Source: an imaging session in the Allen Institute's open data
# VIP cells follow pictures during running and come to mark their absence, most widely at rest

VIP interneurons in visual cortex are known to have two modes. New pictures excite them. Familiar pictures suppress them, and the cells then ramp up when an expected picture fails to appear, even in a stationary mouse (Garrett et al., 2020, eLife). This recording was made on a mouse's second day with a set of pictures, and responses resembling both modes appeared within one hour.

While the mouse ran, some pictures drove its VIP cells strongly, and in the first half hour a missing picture mostly lowered their activity. In the second half hour the same gap began to set off a ramp. During running it appeared in about a quarter of the cells, mostly shallow ones. During long rests it spread to most of the population, including most of the cells the gap had quietened before. VIP cells are usually described as cells of locomotion and arousal. Here their broadest response to a missing picture came when the mouse was still and its pupil small.

## The cells and the experiment

VIP cells, named for the vasoactive intestinal peptide they make, mainly inhibit other inhibitory neurons, especially somatostatin cells. By doing so they can release pyramidal cells from inhibition. Somatostatin cells inhibit them in return, so a small change of input can tip the balance between the two (Millman et al., 2020, eLife). VIP cells also receive excitation from local pyramidal cells and, during running, from acetylcholine (Fu et al., 2014, Cell).

The mouse, a seven-month-old male from the Allen Institute's Visual Behavior project, had learned with other pictures to lick when a repeating picture changed. On this day the spout was withdrawn and it only watched, free to run on a wheel. Eight natural images appeared for 250 ms each, separated by 500 ms of grey. In one hour the image changed 351 times and was omitted 205 times. Grey screens came before and after, and a short film closed the session.

The calcium indicator GCaMP6f reported activity about 11 times a second in primary visual cortex (V1) and the neighbouring lateromedial area (LM). Of 185 detected outlines, 104 were distinct cell bodies with strong signals of their own, 51 in V1 and 53 in LM. Of these, 53 lay near the surface at 75 µm, 47 at middle depths of 150 or 225 µm, and four in LM at 300 µm. Activity is given as percent fluorescence above each cell's quiet baseline (ΔF/F), and rises and falls are points on that scale.

The mouse ran for 36% of the hour. Below, a "pause" is stillness within 20 s of running, and "rest" is stillness beyond that. At rest the pupil was 19% narrower than in running.

## The omission ramp was largest in late rest

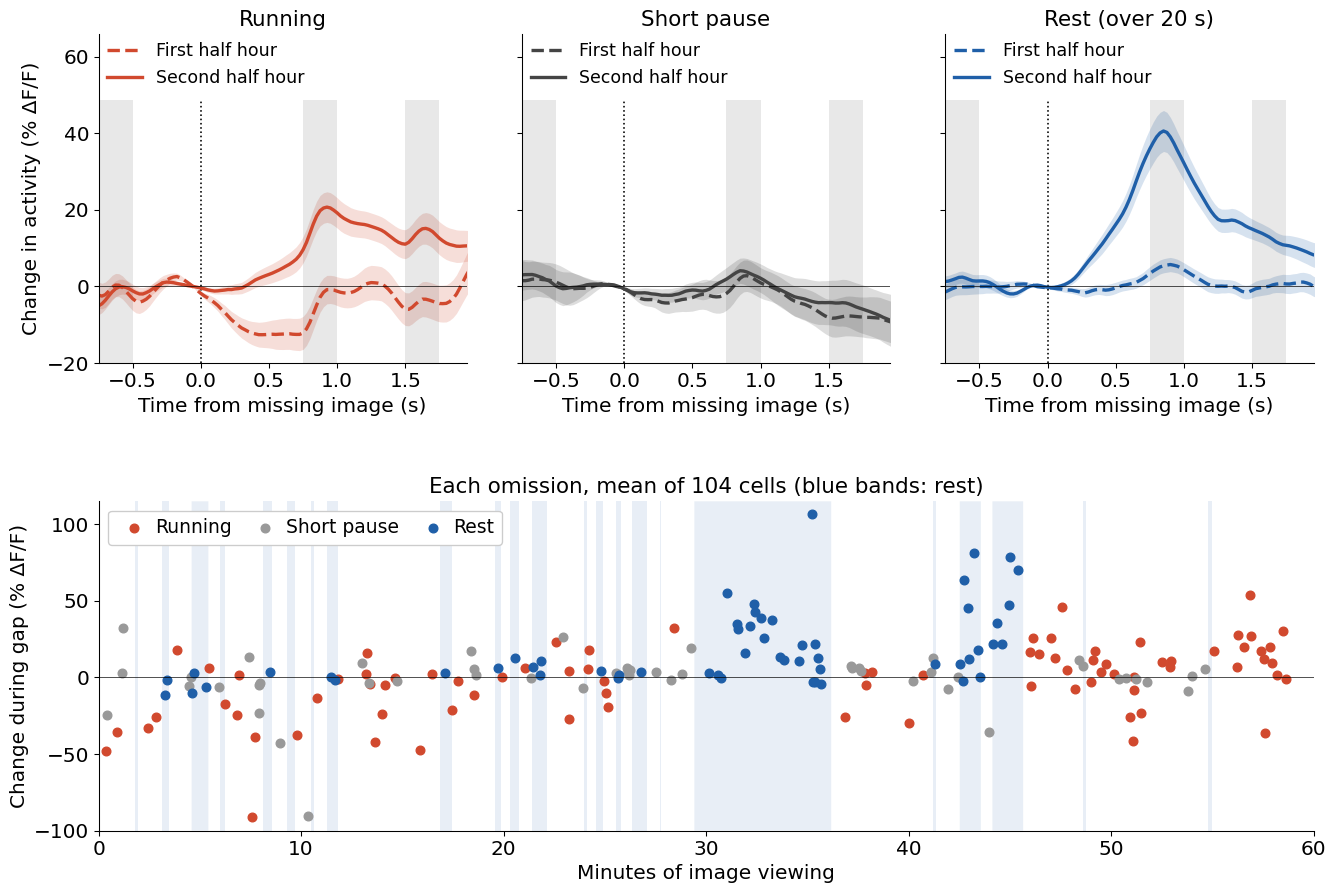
In the upper panels the dotted line marks the missing image and the grey bars mark real ones. Averaged over all omissions, the population rose by only about 4% during the gap. That small number hides responses of opposite sign.

In the first half hour, an omission during running lowered population activity by 12%, and one at rest did almost nothing (+1.5%). In the second half hour, omissions raised activity by 6% in running and by 28% at rest. During short pauses the population barely responded in either half.

The late resting ramp began about 0.25 s after the image was due. It climbed until the next image arrived, peaked at 41% about 0.1 s later, and then collapsed. It appeared in each of three long rests between minutes 29 and 46, with means of 23%, 28% and 46%. Its size varied with the preceding picture, and without the most effective picture it averaged 22%. Movement did not explain it: the 22 omissions with no appreciable movement of wheel, eye or brain gave 36%.

Rest alone was not enough. Early rests had about the same pupil size as late ones and produced almost no ramp. Nor did the late rests simply last longer. Counting only the first 65 s after running, the ramp was still 1.5% early and 27% late. The focal plane appears to have drifted during the hour, but the 39 cells with steady baseline brightness showed the same growth, from 4% to 25%.

The late resting circuit did not always need an omission. It produced 50 population bursts in nine minutes. Of these, 22 were timed to an omission, in windows that covered only 6% of the time. Most of the other 28 built up in an ordinary grey gap and peaked just after the next image appeared. A plausible mechanism is that each picture holds down an excitable VIP network through inhibition, and a long gap gives it more time to escape. Why the network became more excitable is unknown. Growing familiarity with the pictures could do it, and so could a drowsiness that the pupil did not reveal.

## State and time change which cells mark the gap

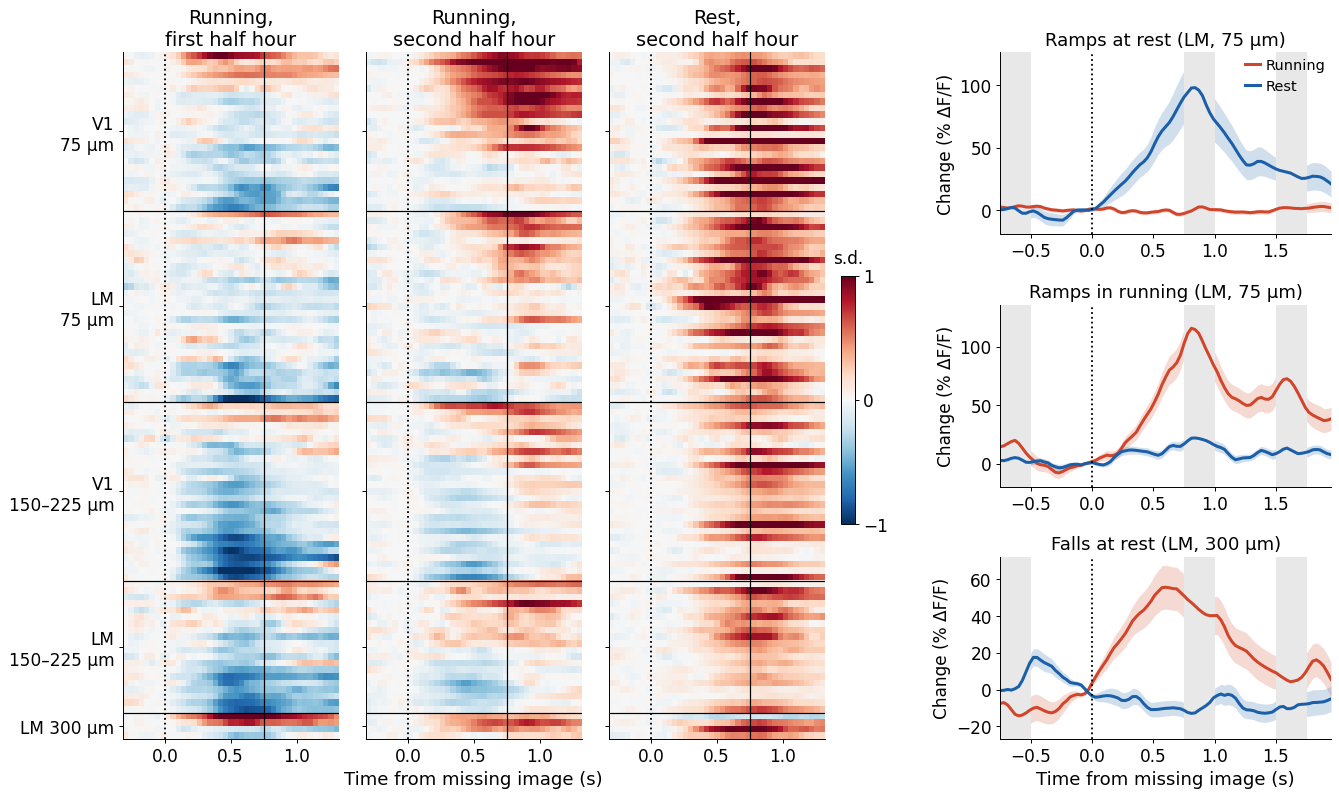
Each row is one cell, in the same order in all three maps. Red means more activity than after an ordinary flash, and the solid line marks the next image. During running in the first half hour, 43 of the 104 cells fell significantly during an omission and five rose. In the second half hour the balance reversed, with 24 rising and nine falling. In late rest, 89 rose and one fell. Those that rose included 36 of the 43 that had fallen in early running.

In running, the response depended on depth. The early fall was strongest at middle depths, where 28 of 47 cells fell. The later ramp was mostly shallow: 18 of its 24 cells lay at 75 µm, 12 of them in V1. In late rest, cells rose at every depth in both areas.

Each state had its own repeatable pattern of strong and weak responders. Separate halves of the trials agreed with a correlation of 0.87 in running and 0.73 at rest, and early and late running still resembled each other (0.64). Between the two states the correlation was only 0.12, and it was 0.09 within the second half hour alone. The resting response is therefore not an enlarged copy of the running one.

Three extreme cells, averaged over the whole hour, show how far this can go. The cell most suppressed by running, at 75 µm in LM, ramped by 74% at rest and not at all in running (top right). Another in the same plane did nearly the reverse, with 77% in running and 14% at rest (middle right). A cell at 300 µm in LM rose by 50% in running and was alone in falling at rest, by 11% (bottom right). The first of these resembles a Reelin-expressing VIP type, thought to lie in layer 1, that is more active in quiet states (Bugeon et al., 2022, Nature). That identity is a guess.

Ramping need not mean that a cell predicts anything. The cells that ramped most in running also preferred the long grey screen to the picture stream (rank correlation about 0.7). The second cell above averaged more than 200% while the mouse ran before a blank screen, against 55% with pictures shortly before. Such cells are probably suppressed by pictures and recover in the gap, while the cells that fall simply lose their visual drive. Electrical recordings in this task likewise suggest that cortical omission ramps are an after-effect of the previous image, and find that omission responses grow during a session (Nitzan and Buzsáki, 2025, Science Advances).

## Running amplifies the response to pictures

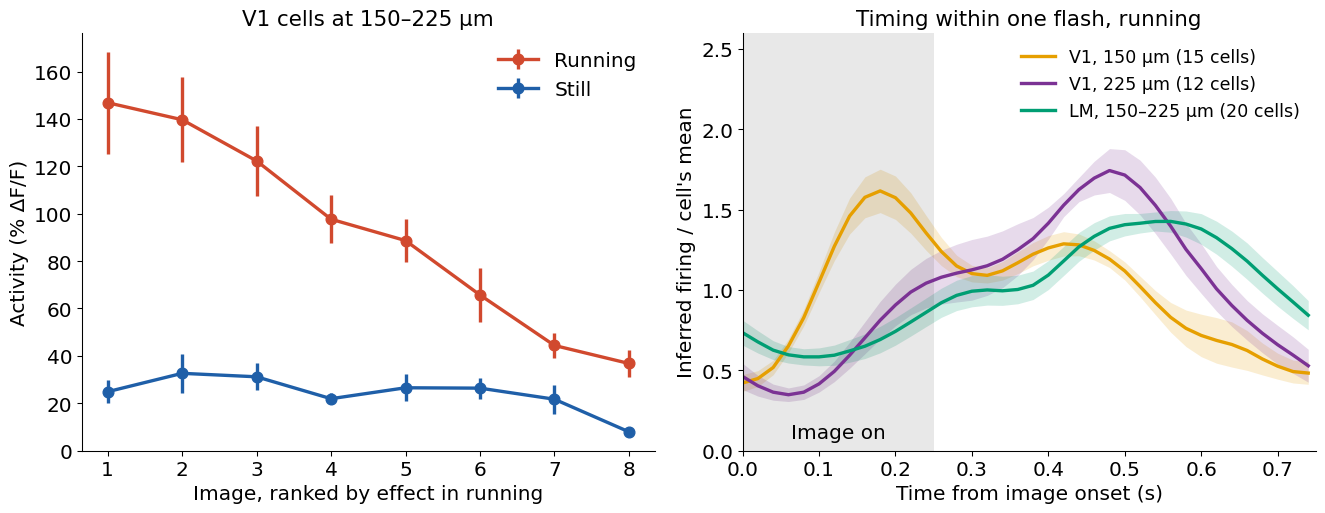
The effect of running depended on what was on the screen. Mid-depth V1 cells averaged 147% for their best image during running and 37% for their worst. In the still mouse, all eight images gave between 8% and 33%. The ranking held on separate trials, where the best three images gave 115% and the worst two 40%. Running speed and pupil size were nearly the same for all images.

During running, 86 of the 104 cells distinguished between images, and 41 still did so at rest. The population's level of activity during one flash and the following grey identified the image 73% of the time on held-out trials in running and 46% at rest, against 12.5% by chance. The pictures therefore reached the resting cells too, but moved them much less.

The mid-depth V1 cells largely agreed about which pictures were best. Their preferences in running correlated at 0.45 between cells, where a cell's agreement with itself was 0.75. Mid-depth LM cells were also selective (0.61 with themselves) but hardly agreed with one another (0.05). The V1 cells may pool input from neighbours that all view one small patch of the picture, and LM cells may sample more varied inputs. However, the difference largely vanished in the still mouse, and only one site in each area was seen.

Image changes followed the same rule as images. A change evoked more than a repeat of the same picture in 74 cells, and the extra response reached half its peak in about 0.1 s. It measured 8.6% in running, with 62 cells significant, and 2.4% at rest, with three. So the two surprises in this task had opposite relations to state: running favoured the changed picture, and late rest favoured the missing one. Acetylcholine may bring VIP cells close enough to threshold in running for visual input to make them fire.

Activity during running faded. In mid-depth V1 it fell, unevenly, from 129% in the first quarter hour to 67% in the last. The cells had not lost their ability to respond, because the closing film drove them to 159% during running. But the fade was not specific to the pictures: activity while running before a blank screen also halved, from 99% before the hour to 50% after it. Meanwhile the pupil during running widened steadily, and the mouse ran most in the last quarter hour. A slow change of state could therefore explain the fade without any learning about the pictures.

## Deeper cells fire after the picture has gone

The right panel above shows firing inferred from the calcium signal across one flash. V1 cells at 150 µm peaked 0.18 s after image onset, and 12 of the 15 peaked while the image was still on, although the group had a second, smaller peak after it. Just 75 µm deeper, nearly all of the 12 cells peaked after it had gone, with the group's peak at 0.48 s. Mid-depth LM cells were late too: 19 of 20 fired more after the image than during it.

The preference for early or late firing was a stable trait of each cell, correlating at 0.85 between separate sets of trials, although late firing in V1 weakened in the second half hour. The late peak depended on the preceding picture. When the picture was omitted, late firing in the deeper V1 cells dropped to between a fifth and three-fifths of its usual level, depending on how firing is inferred.

These cells may be held back by inhibition while the picture is on and rebound afterwards, or they may receive input that signals its disappearance. If they disinhibit their targets, much of that release comes after the picture has gone. With one field per depth, this could be a local arrangement and not a rule of cortical layers.

## VIP cells respond slowly to running, and shallow ones stay quiet in sprints

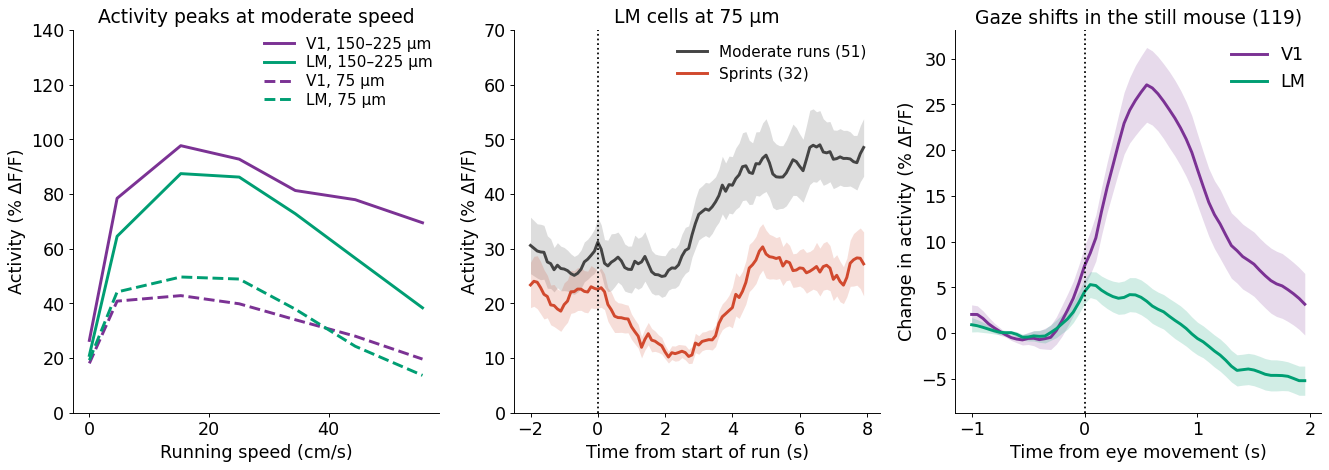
Running raised activity in 90 of the 104 cells and significantly lowered it in one. The median rise was 37% at middle depths and only 10% at 75 µm. This agrees with the known increase of VIP running signals with depth (Dipoppa et al., 2018, Neuron).

The cells made poor speedometers. In long runs the wheel reached half its peak speed in 0.6 s. VIP firing took up to 1.9 s to reach half its peak in V1 and 2.9 s in LM. Population activity was 21% in stillness, 67% at 10–30 cm/s, and only 36% above 50 cm/s. In all, 96 cells were less active at the highest speeds than at moderate ones. The shallow cells were then about as quiet as in stillness.

About a quarter of this decline reflects timing, because the fastest running came early in a bout, before the cells had built up. Compared 1–4 s after the start, sprints and moderate runs did not differ reliably for mid-depth V1 cells. Shallow LM cells kept the clearest difference, 13% in sprints against 31% in moderate runs, at equal pupil size. Shallow V1 and mid-depth LM cells leaned the same way. The four deepest LM cells went the opposite way, 63% against 49%.

The slow build-up suits a neuromodulatory input better than a fast copy of the motor command. The low activity in sprints might reflect inhibition recruited by intense running. The brain also moved more in sprints, 1.5 µm against 0.9 µm sideways, and movement out of the focal plane cannot be excluded.

## With a shift of gaze, V1 cells rise far more than LM cells

The right panel above shows 119 rapid sideways eye movements in one direction, all made while the wheel was still. V1 activity rose by 25%, about as much as for an omission in late rest, and 42 of the 51 V1 cells responded. LM rose by only 3%, with 13 of 53 cells responding. Movements in the opposite direction excited neither area. More than half were returns within 3 s of a shift in the first direction, and activity then fell back from its raised level. The 16 isolated ones changed it by only about 1%.

The pictures were not needed. On a blank screen, 23 movements in the first direction came with a 22% rise in V1 and no reliable change in LM. The shifts also came with a 5% widening of the pupil and a small movement of the brain, so they may be part of a brief fidget. Arousal alone would not easily explain the difference between the areas. The V1 cells may receive a signal about eye or attempted head movement. More simply, the shift may carry the edge of the screen across their receptive fields. Receptive fields were not mapped, so both explanations remain open.

## The cells share more than behaviour explains

Pictures, running, pupil and gaze together predicted 23% of a typical cell's variation from flash to flash on held-out data. The VIP cells at other depths in the same area predicted about 50%.

Beyond the measured influences, pairs of cells still correlated at 0.36 within V1, 0.26 within LM and 0.24 between the areas. Within V1 the correlation fell only a little with distance, from 0.40 for cells less than 75 µm apart to 0.33 beyond 250 µm. Stronger removal of background fluorescence changed these averages by 0.02 or less, which argues against stray light as the cause.

The VIP population thus appears to have one fluctuation that spans both areas, and an added local one in V1. The wide one probably comes from neuromodulation or from movements that were not measured here. The local one could come from shared pyramidal input or from VIP cells exciting each other, as some do by releasing acetylcholine (Granger et al., 2020, eLife).

## What this suggests about the circuit

In this mouse, VIP cells carried no fixed message. During running, the mid-depth cells reported which picture was present and when it changed, while a growing, mostly shallow minority reported blank screen. In late rest, picture responses were weak and most of the population rose together in the gaps. If these cells disinhibit pyramidal neurons, then behavioural state and time in the session together shape whether that release follows a picture or precedes its return.

That last step is inference, since no other cell type was recorded. The measurements come from one animal on one day, and the resting ramp rests mainly on three episodes. They do show that a session average can blend two opposite responses from the same cells.

